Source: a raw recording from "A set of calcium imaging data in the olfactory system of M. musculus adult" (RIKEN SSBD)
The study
The authors use in vivo two-photon GCaMP imaging of sensory neurons, their axon terminals in glomeruli, and mitral/tufted cells, to compare activity during nasal airflow and during odors at several dilutions.

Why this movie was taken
It is one of many recordings, filmed as a narrow strip scanned fast enough (about 28 Hz) to follow single sniff cycles. Living, tracheotomized mouse; olfactory bulb mitral/tufted cells, probably dendrites in glomeruli (inferred), expressing GCaMP3 (brighter when calcium rises). Odor: ethyl hexanoate 1:100 (inferred from the label) for 12 s; onset near 55 s is inferred from signal timing, not recorded. Artificial sniffing, about one cycle per 0.6 s (inferred). Both panels show the same 441 x 24 µm strip, 0.66 µm per displayed pixel. Top: fluorescence, gray. Bottom: dF/F against the mean of 48-53 s, blurred by 4 µm: black no change, red +30%, yellow +80%, white +150% or more, blue -25%, cyan -50%. 274 frames, 0.102 s apart, each the mean of 3 scans, 48.0-75.8 s of an 81 s recording. No motion or bleaching correction; no structure is labelled.

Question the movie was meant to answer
Does mitral/tufted calcium change around and during the odor, where along the strip, and with what timing relative to the sniff cycle?

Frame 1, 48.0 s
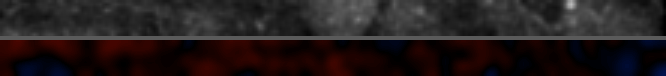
Mitral and tufted cells are the output neurons of the olfactory bulb. Each typically sends one apical dendrite into a single glomerulus, where its tuft receives glutamate from the axons of sensory neurons that share one odorant receptor. Periglomerular and short-axon cells shape that input by inhibition, so an odor can excite some glomeruli and suppress others. Sensory neurons can also respond to the airflow itself, so even clean-air sniffing may drive rhythmic calcium entry. Here the tracheotomy separates nasal airflow from breathing, and an artificial sniff cycle continues while ethyl hexanoate, a fruity ester, is probably about to arrive. GCaMP3 reports calcium entering through voltage-gated channels and NMDA receptors, smoothed by its decay over hundreds of milliseconds.

The tissue is now in its pre-odor state. GCaMP3 fills a mottled neuropil, with a brighter rounded patch, roughly 45 µm across, near mid-strip and a dimmer one beside it; these are probably dendritic tufts in glomeruli cut by the thin strip. A small, intense spot toward one end could be a soma or thick dendrite. Calcium lies close to its baseline mean: most of the strip is slightly above it and a few patches, mainly toward the ends, slightly below. A single frame cannot tell sniff-driven activity from noise, drift or slight movement.

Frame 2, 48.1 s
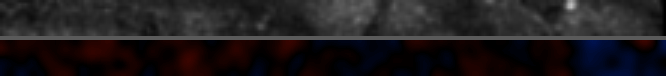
The mitral and tufted cells stay in their resting, pre-odor state, with no clear response in this tenth of a second. Calcium slips slightly below baseline in the neuropil beside the small bright spot, toward that end of the strip, and the brighter mid-strip patch, a probable glomerular tuft, goes from slightly above its mean to about level. Elsewhere, small rises and dips stay mixed.

Such a dip could be the falling phase of a sniff cycle, as excitatory drive pauses and pumps and exchangers clear calcium. It could also be brief inhibition from periglomerular cells. However, GCaMP3 fluorescence usually decays over several hundred milliseconds, so a drop this quick from near baseline fits photon noise or slight tissue movement at least as well. Only repetition at the roughly 0.6 s sniff interval would favor airflow-driven activity.

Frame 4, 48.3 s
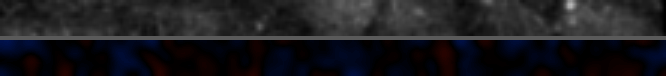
The mitral and tufted cells remain at rest, and no glomerulus shows a distinct response. Across the strip, though, calcium has eased from mostly slightly above its mean at 48.0 s to a mix of near and slightly below it. The probable glomerular tuft at mid-strip and much of the neuropil far from the bright spot now sit a little low, while the neuropil beside that spot has returned to about baseline.

A shared, gradual decline is what a pause between sniffs might produce: sensory axons release less glutamate, and pumps and exchangers clear the calcium left in the dendrites. The dip beside the bright spot lasted about two frames, which makes independent photon noise a slightly weaker explanation than I gave earlier, but small tissue movement could still cause it. These changes are barely larger than the flicker, and the interval covers less than half a presumed sniff cycle, so rhythm cannot yet be judged.

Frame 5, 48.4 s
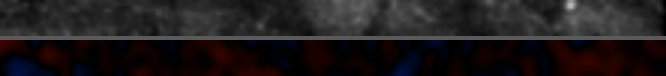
The mitral and tufted cells are still in the pre-odor state, but calcium across the strip has swung from near or slightly below its mean to mostly slightly above it. The rise is weak and broad: it includes part of the probable mid-strip tuft and the neuropil around the bright spot. Small areas stay low, notably at the far end and between the mid-strip tuft and the bright spot.

One possibility is that an air puff of the sniff cycle has excited sensory axons in many glomeruli, so glutamate briefly depolarizes the tufts and opens calcium channels. GCaMP3 rises faster than it decays, so a tenth of a second is plausible for such an upswing. Independent photon noise explains a shared shift poorly, but slight axial movement or a laser fluctuation could produce it too. The change is hardly larger than the flicker, and the previous high, at 48.0 s, was only 0.4 s ago, so this is not yet evidence of a 0.6 s rhythm.

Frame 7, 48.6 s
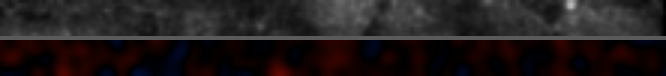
The mitral and tufted cells remain in their pre-odor state, with calcium across much of the strip held slightly above its mean. The broad upswing of 48.4 s has therefore lasted about 0.2 s: it strengthens a little near 48.5 s, then eases in places. The probable mid-strip tuft is now weakly but more evenly raised, and the low areas at the far end and between this tuft and the bright spot have mostly recovered.

Persistence fits a small sniff-driven calcium rise, which GCaMP3's slow decay would prolong, and makes a single-frame laser fluctuation less likely; slow tissue movement remains possible. The finer patches are probably noise, since one between the far end and the mid-strip tuft brightens and fades within about 0.2 s, quick for this indicator. The tuft was also slightly high at 48.0 s, about one presumed cycle ago, but two weak highs do not establish a rhythm.

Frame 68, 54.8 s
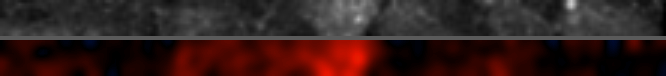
The mitral and tufted cells have begun a strong, spatially selective excitation, probably the first response to ethyl hexanoate. Their calcium was near baseline 0.1 s earlier. It now reaches roughly +25-30% in the probable mid-strip tuft, with a weaker rise of about +10-15% through about 90 µm of neuropil on the side away from the bright spot. The dimmer tuft across the dark gap barely responds. This sharp border fits separate glomeruli receiving axons with different odorant receptors, and it argues against a laser fluctuation or whole-field movement. The rapid onset suggests synchronous glutamate release, with depolarization opening calcium channels in the dendrites. Because odor onset was inferred from the signal, this timing cannot independently confirm the cause.

The preceding six seconds settle the earlier doubt about rhythm. Calcium in every zone rises and falls every 0.60 s, by only 1-4% either side of its mean, through about ten cycles. The zones peak nearly together, with the neuropil beyond the bright spot about 0.07 s ahead of the far end. The strip shows almost no lateral movement at this pace, though axial movement cannot be excluded. Airflow-driven input is the likely source: in other mice, sensory axons and output neurons lock to sniffing without odor, partly through mechanosensation [PMC7378796].

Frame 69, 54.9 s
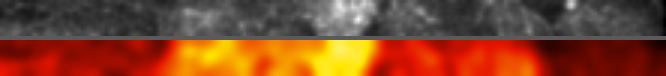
The mitral and tufted cells are now strongly recruited, and excitation has spread to most of the strip within 0.1 s. Calcium in the mid-strip tuft climbs from about +25-30% to roughly +80-90%, and the neuropil that rose with it reaches about +50-75%. This steep growth suggests that dendritic depolarization and probably spiking are opening many calcium channels, while sensory axons keep releasing glutamate.

The dimmer tuft and the neuropil beyond it, almost silent a frame ago, now reach about +25-45%. My earlier reading of that border as responding versus nonresponding tissue was therefore too strict: the border persists, but as a difference in strength and perhaps latency. Lower receptor affinity or stronger inhibition could explain it, although a weak response also crosses the noise later. Another sharp boundary lies just before the bright spot, beyond which calcium rises only about 10%, perhaps partly from out-of-focus light. Such patchiness still fits glomerular selectivity.

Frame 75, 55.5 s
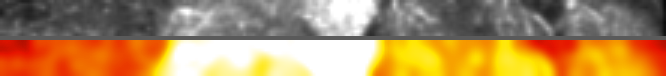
The mitral and tufted cells have gone from a shared onset to responses with different timing. Calcium climbs steeply until 55.1-55.2 s. It then eases at the far end (about +55% to +40%), in the tuft's strong neighbor (about +130% to +120%) and in the neuropil between the mid-strip tuft and the bright spot (about +90% to +65%), before all three turn up again by 55.5 s. This second upswing starts about 0.6 s after the first, matching the pre-odor rhythm, as expected if the next sniff renews glutamate release before the dendrites clear their calcium. One repeat during odor is suggestive, not proof of sniff locking.

The mid-strip tuft stays above +150%, where the display saturates and could hide a dip. Beyond the bright spot, calcium instead climbs without a dip, from about +10% to +60%, even while other areas fall. That independent course weakens my out-of-focus-light explanation and favors a separate glomerulus, perhaps with weaker receptor input or early inhibition delaying it.

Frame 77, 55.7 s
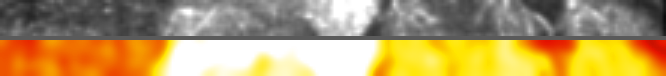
The mitral and tufted cells are completing a second calcium upswing, which is broad but still differs between zones. Calcium at the far end recovers from about +35-40% to +45-50%. The neuropil between the mid-strip tuft and the bright spot rises from about +70% to +80-90%, and the zone beyond the spot from about +60-65% to +75-80%. Most of the gain comes in the first 0.1 s, as a brief new pulse of glutamate, probably from the next sniff, would produce before older calcium has cleared.

The zone beyond the bright spot now nearly matches its neighbor. My suggestion of weaker receptor input there therefore loses ground to a delayed response, through early inhibition or slower recruitment. The dark gap between the zones stays near +30-40%, perhaps a sparsely labelled border between glomeruli.

The mid-strip tuft stays above +150%, but its raw fluorescence dims slightly in part. It may be peaking while weaker zones rise, though movement could also explain this.

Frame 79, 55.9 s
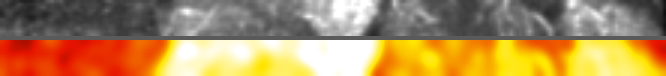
The mitral and tufted cells enter the falling phase of their second calcium swing in most zones, while one zone keeps climbing. Calcium drops at the far end from about +50% to +35%, and between the mid-strip tuft and the bright spot from about +90% to +70%. The mid-strip tuft's strong neighbor, largely above +150% at 55.7 s, falls to about +110-140%; the tuft itself remains mostly saturated. This decline comes about 0.6 s after the first easing, strengthening the case for sniff-locked drive: glutamate release probably pauses while the dendrites clear calcium.

Beyond the bright spot, calcium instead rises to about +85-120%, overtaking its neighbor, and a thin, dendrite-like process there brightens in place. Opposite changes in adjacent zones argue against laser fluctuation or a shared shift in focus. This zone probably belongs to a different glomerulus, with later sensory input or fading early inhibition; the movie cannot separate these.

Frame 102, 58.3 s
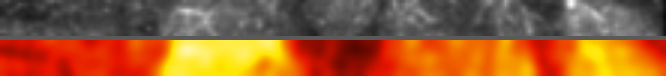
The mitral and tufted cells have moved from a shared onset into a selective, sniff-paced response, while the mid-strip tuft has nearly stopped responding. Its calcium leaves saturation near 56.2 s, falls to about +20% by 57.8 s and stays there with little rhythm, whereas its strong neighbor keeps pulsing between about +80% and +110%. Fine structures stay in place and the border is sharp, so movement or bleaching is unlikely. Sensory-axon adaptation or depolarization block, presynaptic inhibition, or periglomerular inhibition could each have cut the drive; the movie cannot separate them.

Beyond the bright spot, calcium climbs on to about +130% near 56.7 s, rivaling the strong neighbor, before falling. That late peak rules out weak recruitment there. In the last cycle, calcium at the far end and between the tuft and the bright spot bottoms near 57.8 s, peaks near 58.1 s, then falls; beyond the spot it does the reverse, from about +95% to +65% before turning up. A delayed onset is thus too narrow a reading. Before the odor these zones peaked within 0.07 s of each other, so the odor has moved this one by nearly half a cycle, perhaps because each odor pulse brings inhibition or briefly blocks its sensory axons. Opposite phases also argue against a shared focus shift.

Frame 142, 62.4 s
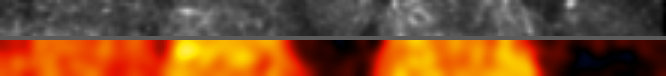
The mitral and tufted cells have settled into a split state: some zones keep following the sniffs while others have gone silent. Beyond the bright spot, calcium has fallen from about +70-85% to its baseline mean, its opposite-phase swings shrinking on the way; the dendrite-like process has faded into the neuropil, and almost no rhythm remains. The mid-strip tuft, already low, is also near baseline. Small dips below the mean are within the flicker, so they are not evidence of active suppression.

The far end, the tuft's strong neighbor and the zone before the bright spot still swing together. They trough near 62.0-62.1 s and peak near 62.3 s, about every 0.6 s. Their peaks do not share one fate: the strong neighbor's have nearly halved (about +110% to +60%), while those before the spot (about +65% to +60%) and at the far end (about +45% to +50%) hold. Odor delivery has therefore probably not failed. Receptor-specific adaptation or depolarization block of sensory axons, or local inhibition, fits this staggered loss; habituation to prolonged odor has been traced mainly to the sensory neurons in other mice [PMC4585128]. The silenced zone's earlier phase shift may have been a step toward failure.

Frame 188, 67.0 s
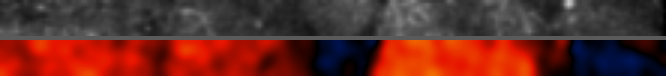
The mitral and tufted cells hold their split state for most of this interval, then miss a beat. At 66.4-66.5 s calcium still peaks at about +55% in the tuft's strong neighbor, +55-60% before the bright spot and +40% at the far end, little below 62.4 s except at the far end. The next upswing, due near 67.0-67.1 s, then fails: the far end stays flat at +25-27%, the zone before the spot near +36-37%, and the strong neighbor sinks to about +20-25%, lower than its recent troughs.

A 12 s odor starting near 55 s would end about now, so the first sniff without odor is the likely cause: three zones lose the same pulse at once, which local failure of one glomerulus would not explain. No valve or airflow trace confirms it.

The zone beyond the bright spot stays slightly below baseline, by about 2-7%, throughout this cycle, and the silent tuft sits at its mean or 1-2% under it. I called such dips flicker at 62.4 s; beyond the spot their persistence now suggests a real, small fall through inhibition or lost airflow drive, although uncorrected bleaching could contribute.

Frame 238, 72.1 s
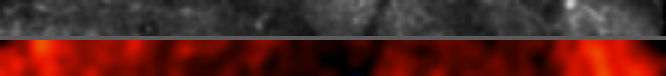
The mitral and tufted cells have reversed their split state: the silenced zone beyond the bright spot is active again, while zones that followed the odor have weakened. There, calcium begins to climb near 69 s, about 2 s after the presumed odor end, and goes from about 5% below baseline to +25-40%, with the dendrite-like process reappearing in place. In contrast, the zone before the spot has sunk gradually from about +37% to +10%, and the tuft's strong neighbor from about +30% to +10%. The far end keeps a rhythm near +20-30%, with less than half its swing during the odor; the mid-strip tuft stays near baseline.

If the odor ended near 67 s, falling concentration may have released sensory axons from depolarization block or lifted local inhibition, letting residual odor or airflow drive this zone. The movie cannot separate these, but recovery argues against bleaching there.

In the latest cycle, this zone troughs near 71.9 s and rebounds by 72.1 s, while the far end peaks around 71.9-72.0 s. Because the opposite phasing returns with recovery, I was probably wrong to suggest that the phase shift was a step toward failure. Nor is it special to this zone: after the missed beat, the strong neighbor and the zone before the spot pulse weakly about a third to half a cycle away from their odor timing, leaving the far end alone on the old beat.

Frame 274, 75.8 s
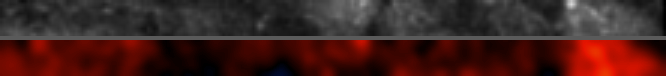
The mitral and tufted cells are winding down, but a small sniff-paced rhythm persists about 8 s after the presumed odor end, and it has returned to the mid-strip tuft. The far end has fallen since 72.1 s and its swing is fading, at about +17-18% around 75.5 s and then +11%. Beyond the bright spot, calcium goes from about +29% at 75.2 s to +16% near 75.5 s, then back to +27%. The tuft pulses with it, between about 0 and +10%, nearly as strongly as before the odor; a raised spot at its edge rises and falls with each pulse, so it is probably the tuft's most active part rather than movement.

Before the odor, the far end, the tuft and the zone beyond the spot peaked within about 0.07 s of one another. The latter two now peak nearly half a cycle away from the far end. A fixed input latency in each zone cannot explain this; odor exposure has shifted their timing, perhaps through altered inhibition or through sensory axons that stay adapted.

The tuft's strong neighbor and the zone before the spot sit near baseline with barely detectable swings, so odor drive there has largely ceased. Airflow alone could pace the active zones, but the raised mean and larger swings at the far end and beyond the spot favor lingering odor or a lasting gain change; the movie cannot separate these.

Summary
Mitral and tufted cells collect glutamate from receptor-specific sensory axons in glomeruli, and local interneurons shape that input. From 48.0 to about 54.7 s their calcium stayed near baseline but pulsed every 0.60 s in all zones, by 1-4% either side of the mean and nearly in step. At 54.8 s, probably when ethyl hexanoate arrived, excitation began in the mid-strip tuft and its strong neighbor. It spread to most of the strip within about 0.1 s, and both were largely at or above +150% by 55.5-55.7 s.

The zones then diverged. The tuft fell to about +20% by 57.8 s. The zone beyond the bright spot peaked late, at about +130% near 56.7 s, and was silent by 62.4 s. The other zones kept pulsing every 0.6 s: the strong neighbor's peaks fell from about +140% to +55%, while the zone before the spot declined less and the far end held near +40-50%. The kymograph, which crosses the strong neighbor, shows this pulsed decline and a steep drop near 67 s, when the three zones missed a beat, probably as odor ended. The silenced zone began to recover near 69 s, and it, the far end and the tuft still pulsed weakly at the end. Three other trials of the same odor and field show the same sequence.

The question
The movie answers most of it. Calcium clearly changes, and where it changes is well resolved: a strong onset at 54.8-55.5 s, a sharply divided response at 62.4 s, loss of drive around 67 s, and late activity from 69 s. The 0.60 s rhythm is present before, during and after the odor, with almost no lateral movement at that pace, so airflow-paced activity without odor is likely. Relative timing is also resolved. Before the odor all zones peaked within about 0.07 s of each other. During it, the far end, the strong neighbor and the zone before the spot peaked about 0.04-0.08 s earlier, whereas the zone beyond the spot moved nearly half a cycle away. Afterward most zones pulsed about half a cycle from the far end. However, no sniff trace is available, so absolute latency cannot be judged, and the shift during odor assumes a constant sniff period. Axial movement is not excluded, odor timing was inferred from the signal itself, and there is no clean-air control.

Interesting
1. The mid-strip tuft, among the strongest at onset, collapses within about 3 s while its neighbor persists. Its sensory axons may enter depolarization block or adapt, or inhibition may silence it. I am confident of the collapse, not of the cause. In other mice habituation to long odors was traced to the sensory neurons [PMC4585128], while inhibition is proposed to explain glomeruli that respond less at higher concentrations [PMC11908152]. Imaging the axon terminals at several dilutions, with and without GABA-B blockade, would help separate these.

2. The zone beyond the bright spot falls silent during the odor and begins to recover about 2 s after its presumed end, in this and the three other trials. Falling concentration could release blocked axons or lift inhibition. The recovery is clear; its link to odor offset is likely but untested. Varying odor duration and concentration with a recorded valve signal and a photoionization detector would test it.

3. Phase is not a fixed property of a zone. The zone beyond the spot takes on opposite phase only with the odor and keeps it afterward, and the tuft, in step with the far end before the odor, returns opposite to it. I am confident of these relative shifts, which repeat across trials, but not of their cause; inhibition timed to each sniff, persistent receptor adaptation or residual odor are candidates. Averaging many cycles on a recorded airflow trace, with clean-air trials and different sniff rates, would distinguish them.

